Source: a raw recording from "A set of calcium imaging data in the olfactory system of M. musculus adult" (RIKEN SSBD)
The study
In vivo two-photon GCaMP imaging of the adult mouse olfactory system (sensory neuron cell bodies, their axon terminals in glomeruli, and mitral/tufted cell dendrites and cell bodies), comparing activity during nasal airflow and during odors at several dilutions.

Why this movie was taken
It is one recording of many, not chosen for what it shows. It films olfactory bulb glomeruli in a living mouse; the signal is inferred to come from mitral/tufted cell dendrites, and the GCaMP variant is not recorded. The stimulus is an increase in nasal airflow (rates unknown) under artificial sniffing, about one cycle per 0.6 s (inferred). Onset at about 43 s is only inferred from signal timing in sampled trials. Both panels show the same 509 x 24 µm strip. Top: gray fluorescence. Bottom: dF/F against the mean of 36-41 s (black no change; red, yellow, white increases; blue, cyan decreases). 264 frames, 0.106 s apart, each the mean of 3 scans, cover 36.0-63.9 s of a 70 s recording. The dF/F is blurred, detector offset is not subtracted, and motion and bleaching are uncorrected.

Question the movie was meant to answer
Does calcium signal in the glomeruli change when nasal airflow is increased, and if so where, when and in which direction?

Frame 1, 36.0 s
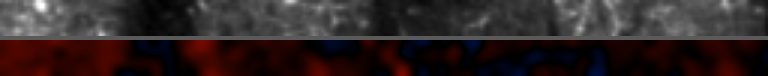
This strip crosses several olfactory bulb glomeruli, the neuropil balls where sensory axons from the nose meet the apical dendritic tufts of mitral and tufted cells. In other work, each glomerulus collects axons from sensory neurons sharing one odorant receptor, and those axons release glutamate onto the tufts while periglomerular and short-axon cells provide inhibition. Airflow alone evokes axon responses in about half of all glomeruli, with strengths that differ between them [PMC13116878], so each sniff can drive the bulb even without added odor. The experiment asks whether stronger airflow raises tuft calcium, or whether added inhibition lowers it in some glomeruli.

GCaMP, inferred to be in mitral/tufted dendrites, fills patches of finely mottled neuropil that are probably glomeruli. The dark gap beside the first one probably holds periglomerular cell bodies or vessels. The broad dim zone in the middle is more likely another glomerulus with low resting fluorescence, because in a benzaldehyde trial of this field its tufts more than double their signal, almost edge to edge.

The tufts are now in their pre-stimulus state, under ongoing artificial sniffing. Calcium sits about 7% above its baseline average in the first glomerulus, 3-4% above in its neighbour across the gap and at the far end, and near its average in the dim and branching glomeruli. This unevenness could reflect sniff-locked or spontaneous activity, but one frame cannot separate those from brain motion.

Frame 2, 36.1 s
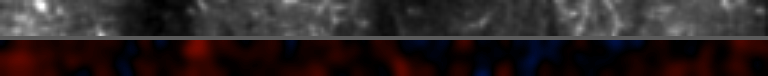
The tufts stay at rest, but those of the first glomerulus already lose some calcium within this tenth of a second, roughly a sixth of one artificial sniff. Their average falls from about 7% to 4% above baseline, most clearly on the side bordering the dark gap, while the dim and branching glomeruli change by well under 1%. A fall shared by a whole glomerulus is more than frame noise, and it could be the decay that follows a sniff.

The first glomerulus, the near edge of its neighbour across the gap and the far end all remain mildly raised through both frames. That persistence fits slow indicator kinetics: GCaMP signals generally take hundreds of milliseconds to decay, so calcium from an earlier sniff could carry over, though a small tissue shift could do the same. Smaller patches that appear or vanish within one frame are more likely noise than dendrites switching on and off. A thin process along the border between the neighbour and the dim glomerulus is also raised in both frames; it is visible in raw fluorescence, so it is a real structure.

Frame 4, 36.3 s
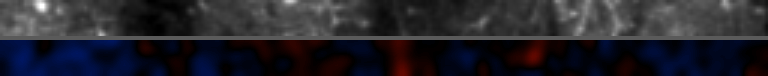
The tufts in the glomeruli at both ends of the strip dip together from slightly above to slightly below their baseline average. The first glomerulus passes near zero on the way and ends about 6% low across most of its neuropil; the far one ends about 3% low, and the neighbour across the first gap sinks from slightly raised to its average. Because each glomerulus falls as a broad domain, pixel noise alone is a poor explanation. The tufts may be losing calcium between artificial sniffs as sensory drive wanes, since 0.2 s is about a third of a cycle. The dim and branching glomeruli change by about 1% or less, so a depth shift shared by the whole strip does not readily explain the dip; only a return every 0.6 s or so would favor sniffing.

In the dim glomerulus, the thin border process stays raised, and a second fine process near the branching glomerulus has brightened in both raw fluorescence and dF/F. Single dendrites may be active there, or slight focus changes may have brought them into view. The dip precedes the inferred airflow onset by nearly 7 s, so it shows resting variability, not airflow-driven suppression.

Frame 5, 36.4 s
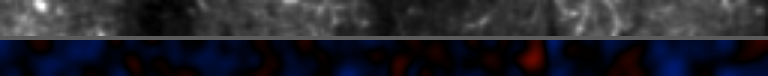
The tufts of the first glomerulus begin to recover from their dip, while those at the far end and in the neighbour across the first gap are still sinking. In the first glomerulus the broad deficit halves and breaks up, and part of its outer side returns to the baseline average or just above it. The far end reaches its own low now, a tenth of a second after the first. Partial recovery within a tenth of a second could reflect a new sniff's input reaching the first glomerulus, with the others trailing in the same cycle. One frame of lag does not rule out a shared sniff-locked rhythm, although a single cycle cannot establish one. Bright processes hold their positions, so sideways tissue movement is unlikely to explain the change.

In the dim glomerulus, the thin border process weakens and shortens. The fine process beside the branching glomerulus stays bright for a second frame, about 8% above its baseline in both; it could be a local dendritic calcium rise or slight motion in depth. The tufts remain in their resting fluctuations.

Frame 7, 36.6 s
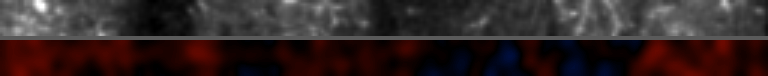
The tufts at both ends of the strip swing back above their baseline average, to about 7-8%, about 0.6 s after the first glomerulus was last clearly elevated. That is roughly one artificial sniff, so the pattern now fits a cycle in which each sniff briefly drives sensory axons and tuft calcium falls between sniffs. The first glomerulus rises first, and the far one follows about a tenth of a second later, as it did when they sank, so the two may share one rhythm with a small lag.

The rise also reaches the glomerulus across the first gap, at about half the size, while the dim glomerulus beyond and the one with branching processes stay within 1% or so of their averages. Different sensory input or local inhibition could explain that unevenness. A rhythmic depth shift remains possible, but it would have to spare those two glomeruli, and one cycle cannot establish periodicity. The fine process beside the branching glomerulus is fading. All this precedes the inferred airflow increase.

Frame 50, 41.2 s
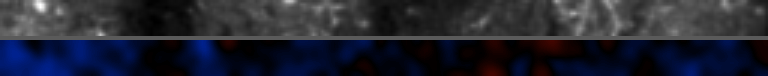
The tufts are still in their resting rhythm at 41.2 s, about 2 s before the inferred airflow increase, and that rhythm now has firm support: the first glomerulus, its neighbour and the far end have cycled every 0.60 s since the start, as expected if each artificial sniff briefly drives sensory axons. In the latest cycle, calcium in the far-end glomerulus climbs to about 8% above its average and returns below it, while the first glomerulus rises from low to near its average and sinks again. The far end falls later than the first, and over all resting cycles it trails by about 0.06 s, a small but steady lag. In other work, tufted and mitral cells lock to different phases of the sniff [PMC7378796], so sensory timing or a different mix of tufts could set such a lag.

The first glomerulus and its neighbour now barely reach their averages at the peak, whereas they exceeded them at 36.6 s. Their cycles have hardly shrunk, so the cycle mean has slipped more than the sniff response, which fits bleaching, slow depth drift or lower tonic activity better than loss of sniff drive. The dim and branching glomeruli show hardly any rhythm, so motion of the whole tissue is an unlikely source.

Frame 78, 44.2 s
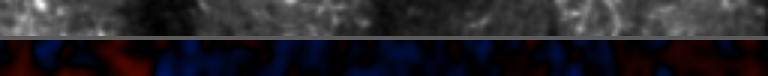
The tufts show no clear airflow response about 1.2 s after the inferred onset; they still follow their resting rhythm. In the first glomerulus calcium rises from low to about its baseline average, sinks about 8% low at 44.1 s, and is slightly raised again now, with troughs about 0.5-0.6 s apart, as expected of sniff-paced input. The far glomerulus crests about 0.1-0.2 s after the first, at 44.0 s, and so is still modestly raised during the first one's latest trough. Its crest is smaller than the one at 43.3 s and within the resting range, so nothing yet suggests that calcium is building up between sniffs.

The glomerulus across the first gap stays slightly below its average, swinging weakly with the first. That continues the slow slip of its resting level, so it is no evidence for inhibition. The dim middle glomerulus sits 1-3% low throughout rather than rising when the first one is low.

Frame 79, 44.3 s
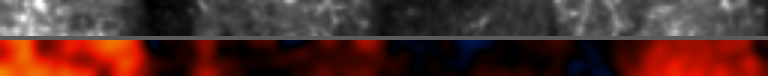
The tufts of the first and far-end glomeruli now respond strongly. Within a tenth of a second, calcium jumps from near baseline to about 34% above it in the first glomerulus and 22% in the far one, well above any resting peak seen so far, and the raw GCaMP signal brightens too. The rise fills each glomerulus and stops sharply at the first dark gap, as expected if sensory axons sharing one receptor release glutamate together, depolarizing the tufts and opening calcium channels. Stronger airflow probably supplies that drive mechanically, though trace odor in the air could contribute.

The glomerulus across the gap rises only weakly, mostly at its near edge, while the branching and dim glomeruli stay at baseline, so input or local inhibition differs between glomeruli. Bright processes hold their positions and the rise is selective, making motion an unlikely sole cause.

The jump comes on the rising phase of the resting rhythm, as if the first strong sniff arrived on time. Airflow could therefore have been stepped up at any point since the previous sniff, about half a second earlier, and still show first now; an onset as early as 43 s would have spared at least one sniff and is less likely.

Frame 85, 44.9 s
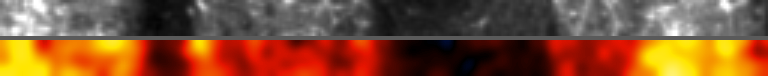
The response recruits more of the bulb, with calcium building up in further glomeruli at their own pace. Tufts of the first glomerulus peak near 67% at 44.5 s, fall to about 40% by 44.7 s and climb again at 44.9 s; the far-end ones peak about a tenth of a second later, near 83%, and dip less. Neither returns to baseline, as expected if strong sniff-paced input arrives before calcium and GCaMP can decay.

The glomerulus across the gap reaches about 25% and then holds, highest at its near edge, before edging up. The branching glomerulus climbs until about 44.8 s, also to about 25%. It keeps rising while its bright neighbour dips, so stray light from that neighbour cannot be the whole cause. Weaker or higher-threshold sensory drive, or early inhibition, could explain these delays.

The dim middle glomerulus rises only about 3% above its baseline average, which scattered light from its neighbours might account for. It is not blind to input: in the benzaldehyde trial of this field its tufts rise more than 100%. Its near silence here therefore argues both against a uniform brightness artifact and for a glomerulus that airflow hardly drives.

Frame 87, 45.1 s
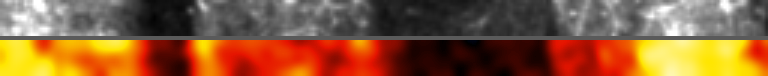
The tufts receive what looks like a second sniff-paced wave on top of calcium left from the first, and the response reaches its height. The first glomerulus crests at 45.0 s, about 72% above baseline and 0.5-0.6 s after its earlier peak, close to one artificial sniff. The far-end tufts crest a tenth of a second later, at 45.1 s, near 98%; they have been the most strongly raised in the strip since 44.5 s, although the first glomerulus led at onset. Stronger summed drive, slower calcium clearance or less inhibition at the far end could explain that larger rise.

This wave adds clearly to the weaker responders. The glomerulus across the gap climbs from about 25% at 44.8 s to 37%, and the branching one, after a brief dip at 44.9 s, reaches 28%, the highest either has been. Calcium is thus summing from sniff to sniff there too. One small spot within the first glomerulus stays less raised throughout, possibly a process or cell body that shares little of the input. The dim middle glomerulus stays within 5% of its baseline.

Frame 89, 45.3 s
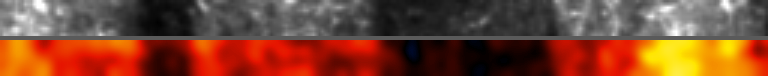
The tufts are losing calcium between two sniff-paced waves, but they stay well above their pre-stimulus average. The first glomerulus falls fastest, from about 69% to 40% above baseline between 45.1 and 45.3 s, across nearly all its neuropil. This low comes about 0.6 s after its dip at 44.7 s, so the strong response probably still follows the artificial sniff. Between sniffs, glutamate release from sensory axons likely wanes and the tufts clear calcium, perhaps aided by local inhibition.

The far-end tufts fall over the same two frames by almost as much, from about 98% to 73%, and remain the most raised. They lose a quarter of their rise while the first glomerulus loses two fifths, which fits slower clearance, longer drive or simply their later place in the cycle. The glomerulus across the gap also sinks, by about a third and most clearly at its two edges, so its tufts share the rhythm. The branching glomerulus loses only about 3 points, which argues against a uniform brightness drop. Tiny below-average spots in the dim middle glomerulus are within noise, not evidence of inhibition.

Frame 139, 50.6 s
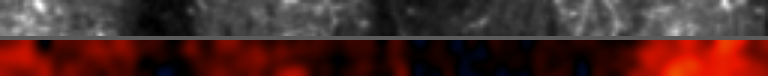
The tufts' airflow response has mostly subsided, leaving a smaller, sniff-paced rhythm. Averaged over a sniff, calcium in the first glomerulus has dropped from about 60% to 17% above baseline since 44.8 s and in the far-end one from about 85% to 23%, nearly the same fraction. The steepest loss comes between 45.5 and 47.2 s. Over the latest cycle, the first glomerulus falls to about 9% at 50.1 s, crests at 26% near 50.4 s and sinks again; the far-end tufts lag by about a tenth of a second, moving between about 14% at 50.2 s and 33% at 50.5 s. Their swings are about equal, so the far end keeps a somewhat higher floor rather than a weaker rhythm. Each sniff probably still drives sensory axons, but with less calcium carried over. Receptor adaptation, reduced transmitter release, local inhibition or a change in airflow could explain this.

The branching glomerulus has fallen to about 5%, and the one across the first gap swings between about 3% and 13%. The thin process at the border of the dim glomerulus, seen at the start, has been raised again since about 49.4 s and stays so throughout the cycle; slow drift may have brought it into focus. Below-average patches in the dim glomerulus are offset by raised ones and its mean stays at baseline, so small tissue shifts explain them better than inhibition.

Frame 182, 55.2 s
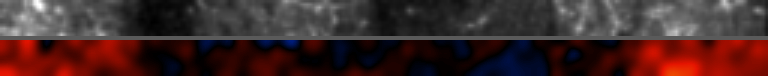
The tufts' airflow response has narrowed mainly to the two end glomeruli, where a sniff-paced rhythm continues about 11 s after onset. In the first glomerulus, calcium crests about 21% above baseline at 54.7 s, drops to about its baseline average at 55.0 s and is rising again by 55.2 s. That crest clearly exceeds those near 41 s, and the swing of 17-19% is about half as large again as at rest, so each sniff probably still drives its sensory axons more strongly than before, with little calcium carried over. The far-end tufts swing almost as much but stay about 10% raised even in the trough, though less than at 50.6 s, which fits slower clearance or more sustained input.

The glomerulus across the first gap now hovers around its average with a weak ripple, and the branching one stays within a few percent of it, suggesting weaker or more adapted drive; bleaching could contribute. The mean of the dim middle glomerulus is unchanged despite some low patches, so it shows no inhibition. The thin border process seen at 50.6 s has faded from both raw signal and dF/F since about 52 s. It was also visible before the airflow increase, which favors a focus shift over a response to airflow.

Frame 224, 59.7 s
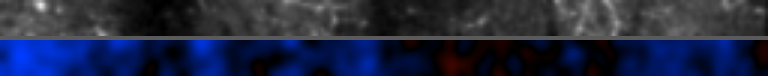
The tufts' airflow response has ended and reversed. The last clearly raised sniff pulse crests at 56.4-56.5 s; both end glomeruli then fall together through baseline by about 56.8 s and are 7-14% below it by 57.3 s, where they have stayed. Stronger airflow probably stopped near 56.5 s, about 12 s after the first response. The decline at 50.6 s therefore happened during continued drive, which makes adaptation or inhibition likelier than offset as its cause. In the benzaldehyde trial of this field, the far-end tufts hold their high level until about 55.5 s, so neither the indicator nor the tufts are bound to run down.

A sniff rhythm persists, with a low crest near 59.4 s, but its swing is less than half the resting size, so each sniff probably delivers less input than before the stimulus. Sensory axons may release less glutamate because their receptors or terminals remain adapted, or periglomerular inhibition may outlast the stimulus. The glomerulus across the first gap is also about 8% low, whereas the branching one is only 1-3% low and the dim one is at baseline. That unevenness, and the rapid settling to a flat level, make uniform bleaching a poor explanation. The first glomerulus and its neighbour were already slipping before onset, so drift may add to their undershoot.

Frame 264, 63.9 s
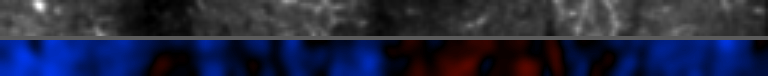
The tufts of both end glomeruli stay below their pre-stimulus average to the end, yet still follow a sniff-paced rhythm. In the first glomerulus, calcium is lowest at about 63.4 s, 18% below baseline, rises to a still-low crest near -9% at 63.6-63.7 s and sinks again by 63.9 s; the far-end tufts swing about half as much. The first one's swing, about 4-6% soon after the fall, is now about 8%, so its sniff response may be recovering toward its resting size while its mean stays low.

The undershoot has lasted more than 6 s, too long for slow indicator decay. Uniform bleaching fits poorly, because the branching glomerulus is only 3% low and the dim one is not low at all; in the benzaldehyde trial of this field, where the first glomerulus is not excited, it ends only about 3% low. Receptor adaptation or lasting inhibition could explain the undershoot, but activity-dependent indicator loss or slow depth drift could add to it. The dim glomerulus rises 2-3% in the last two frames as the end glomeruli sink, too briefly to interpret.

Overall, the clearest response is a selective, glomerulus-specific calcium rise from about 44.3 s, strongest at the two ends, shrinking to sniff-paced pulses and ending near 56.5 s. The low level afterward is consistent, but its cause is not established.

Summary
In the olfactory bulb, sensory axons sharing one odorant receptor converge on a glomerulus and excite mitral/tufted dendrites, whose calcium GCaMP probably reports here. From 36.0 to about 44.2 s, tufts in the first glomerulus, its neighbour across the gap and the far end cycled by a few percent every 0.60 s, paced by artificial sniffs. At 44.3 s calcium jumped in the two end glomeruli. The neighbour and the branching glomerulus followed more slowly and weakly. Calcium summed over two sniffs to a peak at 45.0-45.1 s: about 72% in the first glomerulus, 98% at the far end, 37% in the neighbour and 28% in the branching one. The dim middle glomerulus stayed within 5% of baseline.

The response then declined, fastest between 45.5 and 47.2 s, in nearly the same proportion in both end glomeruli to 50 s, while each sniff still gave a pulse larger than at rest. Near 56.5 s both ends fell together, and by 57.3 s they were 7-14% below their pre-stimulus average, where they roughly stayed. Airflow probably returned to its resting rate then, so the earlier decline likely reflects adaptation or inhibition during continued drive. In other work on repeated odor, tuft responses declined while axon input stayed relatively stable [PMC8474650]; whether that holds for airflow cannot be seen here.

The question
The movie largely answers where, when and in which direction; it cannot prove the cause. Glomerular calcium changes around the airflow increase, and the first change is a rise. It begins at 44.3 s, on the rising phase of the sniff rhythm, so the airflow step could have come up to about half a sniff-second earlier. The rise is strong in both end glomeruli and weak across the first gap; the branching glomerulus is at baseline at 44.3 s and 25% up by 44.8 s. It lasts about 12 s. No glomerulus is clearly suppressed during the stimulus. Afterward the two ends and the first one's neighbour sit below baseline, with smaller sniff pulses. One trial, with stimulus times unrecorded, cannot prove that airflow caused the rise.

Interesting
1. Airflow and odor select different glomeruli in this field. The dim middle glomerulus barely responds to airflow but more than doubles its signal in the benzaldehyde trial, while the first does the opposite: up 72% here, about 5% down there. I am confident of the contrast, from one trial each. Receptor-specific mechanical sensitivity is the likely cause, as airflow responses differ between glomeruli in other work [PMC13116878]. Repeats with filtered air and axon imaging would separate mechanical drive from trace odor.

2. The far end trails the first glomerulus by about 0.06-0.09 s in every period, at rest, during the response and afterward, although the size of the rhythm changes severalfold. My confidence in the lag is high. Different axon timing or a different share of tufted and mitral dendrites could set it; these cells lock to different sniff phases [PMC7378796]. Imaging axons and tufts together with a recorded sniff signal would decide.

3. After the fall near 56.5 s the end glomeruli stay about 10-15% low for over 6 s and their sniff pulses shrink to about half or less of resting size, with the first one's starting to recover. The branching and dim glomeruli hardly change, so uniform bleaching is unlikely. My confidence in a lasting drop of drive or added inhibition is moderate, because the first glomerulus was already slipping before onset and depth drift is uncorrected. Motion-corrected repeats with a calcium-insensitive reference dye and no-stimulus trials would test it.

